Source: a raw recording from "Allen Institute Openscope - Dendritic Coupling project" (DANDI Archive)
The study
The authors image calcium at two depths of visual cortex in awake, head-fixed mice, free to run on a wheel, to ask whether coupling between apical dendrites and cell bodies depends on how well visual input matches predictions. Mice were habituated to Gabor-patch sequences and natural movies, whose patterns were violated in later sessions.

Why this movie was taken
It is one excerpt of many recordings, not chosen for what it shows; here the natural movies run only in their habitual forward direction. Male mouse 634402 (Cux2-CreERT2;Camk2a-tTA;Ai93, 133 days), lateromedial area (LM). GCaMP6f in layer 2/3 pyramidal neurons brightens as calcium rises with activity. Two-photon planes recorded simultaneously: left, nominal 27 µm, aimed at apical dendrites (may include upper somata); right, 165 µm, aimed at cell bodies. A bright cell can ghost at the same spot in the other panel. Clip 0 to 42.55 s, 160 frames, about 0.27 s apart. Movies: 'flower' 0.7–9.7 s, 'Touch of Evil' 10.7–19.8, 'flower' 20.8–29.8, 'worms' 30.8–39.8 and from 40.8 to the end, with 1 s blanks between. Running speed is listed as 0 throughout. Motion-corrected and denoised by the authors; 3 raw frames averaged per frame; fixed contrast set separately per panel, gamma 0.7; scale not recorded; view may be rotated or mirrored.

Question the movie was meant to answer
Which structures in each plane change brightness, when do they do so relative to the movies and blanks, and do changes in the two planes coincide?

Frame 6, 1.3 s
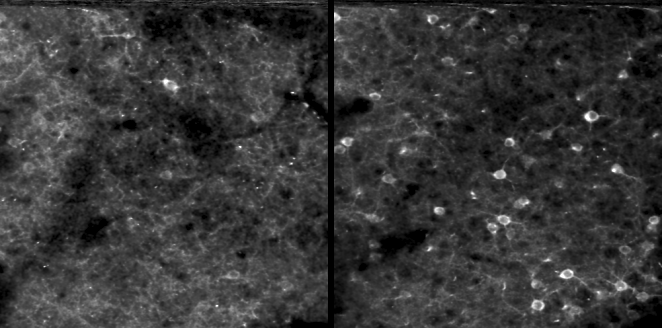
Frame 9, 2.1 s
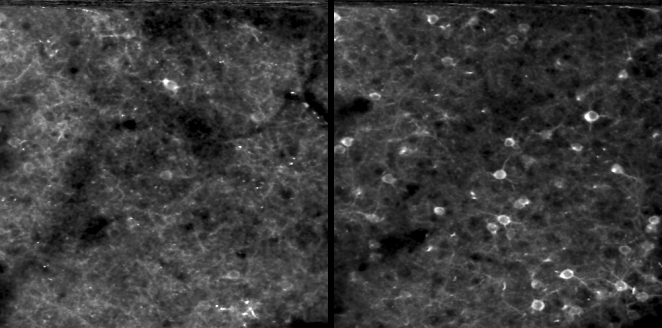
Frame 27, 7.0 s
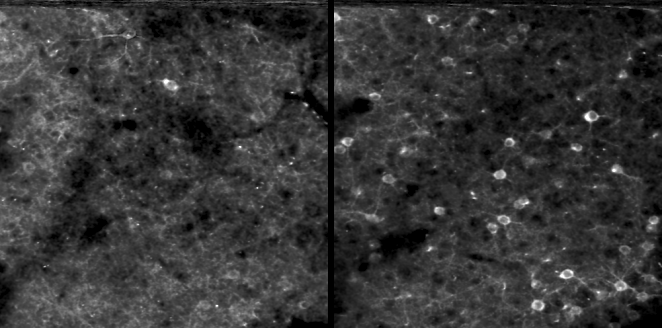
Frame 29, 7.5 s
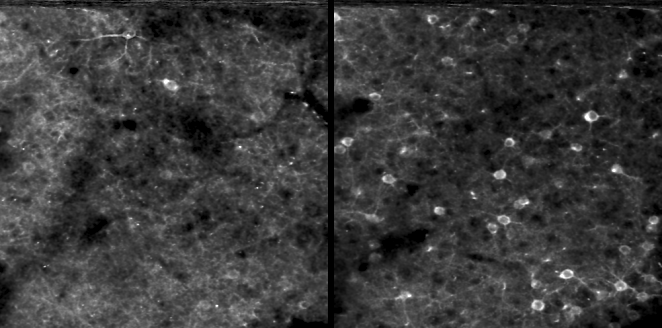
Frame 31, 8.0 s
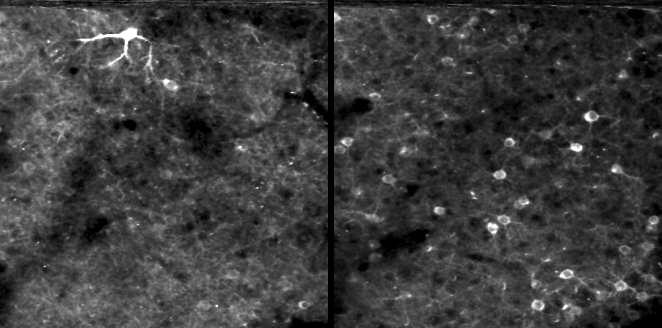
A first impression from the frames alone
Repeat events tend to recur at the same elapsed time in the trial, although the film differs. Taken one by one, the notes find no film locking. Taken together, many repeats are about 10, 30 or 40 s apart, close to multiples of the roughly 10 s film-plus-blank cycle. Central deep soma: 2.4-2.7 and 12.3-12.6 s. Edge soma: 3.2-3.5 and 13.1-13.6 s. Punctum-segment pair: 19.0 and 28.9 s. Lower cluster soma: 19.5-19.8 and 29.4-29.7 s. Forked dendrite: about 20.6 and 30.5 s. Superficial neuron: 8.0 and 38.0 s. Puncta group: 0.5 and 40.7 s. Film identity usually differs between the two events, so content is not the common factor. Possible causes are a signal of time since onset learned during habituation, generic onset or offset dynamics, or an infraslow (about 0.1 Hz) state rhythm that happens to match the trial period. Against it: each structure skips most cycles, and other repeats do not fit (tuft patch 2.1 and 18.2 s; a soma 3.7 and 19.0 s; a trio cell 12.3 and 36.4 s; extra lower-cluster bursts near 1.1 and 8.0 s). The matches were chosen after the fact.

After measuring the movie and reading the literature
Cells replay with the film, not a clock
In this mouse, many cells and dendrites flash again about one film cycle later, and the same places flash in the same order in a recording made 27 days earlier, but displaced by about 4.5 seconds and only in certain trials, so they are probably following the film on screen while the film names and start times listed for at least one clip are probably wrong.

The stimulus clock record and the true film order are not available here, so the cause proposed below is inferred; what follows separates it from what is seen.

The reader noticed that sparse calcium events in layer 2/3 cells and superficial dendrites of area LM tend to recur one film-plus-blank cycle later although the listed films differ. The recurrence is real. The named structures brighten at the stated times, well above noise, and an unselected detector finds more such repeats. In differently labelled trials 12 of 30 same-unit pairs share a phase, against 3.0 expected (p=0.0006). It repeats in two of three other film clips and is not found in the same mouse's Gabor clip. Most units fire once, 18 of 30 pairs do not fit, and main shows no excess at 20 s.

The interpretation, a time-in-trial signal regardless of film, is not supported. The main test used a recording of the same field 27 days earlier. Matched positions fire in the same order, displaced by 4.4-4.5 s within the cycle: 118 of 322 event pairs, 18 at zero offset. A clock started at the listed onsets predicts zero. Either plane alone gives 4.4 s, more clearly in the right plane.

If an onset list is wrong, a displaced clock could still do this, so the second line matters: trials resemble each other in blocks. In the earlier clip, trials 1, 3 and 4 match (19/33) and other pairs do not (0/14), against the labels. In this clip, blocks fit best with boundaries 5.5-7 s after listed onset (13/22 in, 1/16 out), and the cross-session offset gives 5.6 s. With these groups, cross-session matches are 102/207 within and 13/108 between, the latter near chance. The groups were the best of many and have no p value; an alternative boundary in main fits nearly as well.

The simplest account is film-locked activity of the kind described for V1 in PMC8397750, with annotation that does not match the screen in this clip, the earlier one or both. Averaging and denoising are unlikely to explain it; pairing of excerpt and event list could have produced the 'film differs' part. Whether the error lies there or in the source table is untested. The cross-session evidence is one mouse and one pair of sessions, and rec_15984122 shows no effect (2/19).

Statements about film or blank locking in these two clips should wait until stimulus times are checked. Realigning the full session would decide: same-film trials should match and different-film trials should not. No source paper was found.

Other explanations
(a) Elapsed-time-in-trial signal, about 7%. For: p=0.0006 recurrence across listed labels. Against: 4.4 s cross-session offset from listed onsets, and trials that drop out as blocks. The offset alone would not exclude a clock if one clip's onsets are wrong; the block structure is then the evidence, and it is post hoc. Scalar growth of timing scatter (abstracts only) also speaks against it; V1 interval timing was not engendered by neutral outcomes.
(b) Generic onset/offset responses, about 3% as main cause. Recurrence persists 2-9 s after listed onset, though listed onsets may be wrong.
(c) Free 0.1 Hz rhythm, about 2%. Against: period equals the cycle in three clips, no effect in one Gabor clip, and no 20 s recurrence in main.
(d) Chance or after-the-fact selection, about 2%. Against: unselected tests, 2 of 3 other clips.
(e) Processing. Averaging 3 frames limits timing to 0.27 s but cannot make events 10 s apart. Denoising, motion (at most 0.1 px) and ghosting are unlikely to create matching events in sessions 27 days apart (inference); about 1%. Excerpting is different: the clip's time axis and event list were assembled separately from the pixels, so excerpting could have produced the apparent 'film differs' part. That is within my main explanation.
(f) Films as listed but sharing features at the same times, about 3%. Does not explain same-label trials failing to match.

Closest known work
Nearest: PMC8397750 (opened, passages): mouse V1 L2/3 neurons answer repeated natural film clips with sparse episodes, precise in time across weeks but variable in gain. Same: sparse, timed, unstable in strength, persistent over weeks. Differs: V1 not LM; no superficial dendritic plane in the passages read. Left as new: at most the same in one LM field including a superficial plane, in one mouse, which is an extension and not a new phenomenon.
PMC13496207 (opened, passages): intrinsic timing and ramping in visual cortex over 0.5-2.5 s; slow ramps, not discrete events at 7-10 s.
PMC10849505 (opened, passages): learned sequence timing in V1 L2/3 and temporally specific activity in grey periods; about 1 s intervals.
PMC7973048 (opened, passages): V1 interval timing follows reward, not neutral outcomes.
PMC5747522 (abstract only): pigeon thalamus keeps an entrained light/dark rhythm for seconds to minutes.

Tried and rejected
- Free 10 s rhythm: no support in the Gabor clip's event test. Its left-plane autocorrelation does have a small bump near 10 s (0.056), which speaks mildly for a rhythm; its events give 3/23, null 2.3.
- Dense pattern correlation to identify films: inconclusive. It agreed for W1-W3, W1-T4 (other6) and T1-T4, T1-F3 (other3), but main F1-T2 and F3-W4 and other6 W3-T4 showed little.
- Cross-session matching at zero offset: no excess (6/95, null 9.4). The scan of all offsets, made after that, gave 4.4 s.
- Clock error of about 0.6% suspected from the 9.93 s recurrences: my frame interval (duration/160 rather than 3/11.21 s). Recurrence and cross-session tests were rerun with the right clock; the within-clip boundary scan was not.
- Label-permutation p values are too lenient because assemblies fire together: main against Gabor, right plane, also reached p=0.002 at fraction 0.19, and other6 against Gabor p=0.006 at 0.20, compared with 0.40 for film against film. In the left plane the contrast is 0.32 against 0.23 and 0.26, which is modest.
- A common whole-trial label shift: none found by hand.
- Gabor-period locking in other4: not pursued.

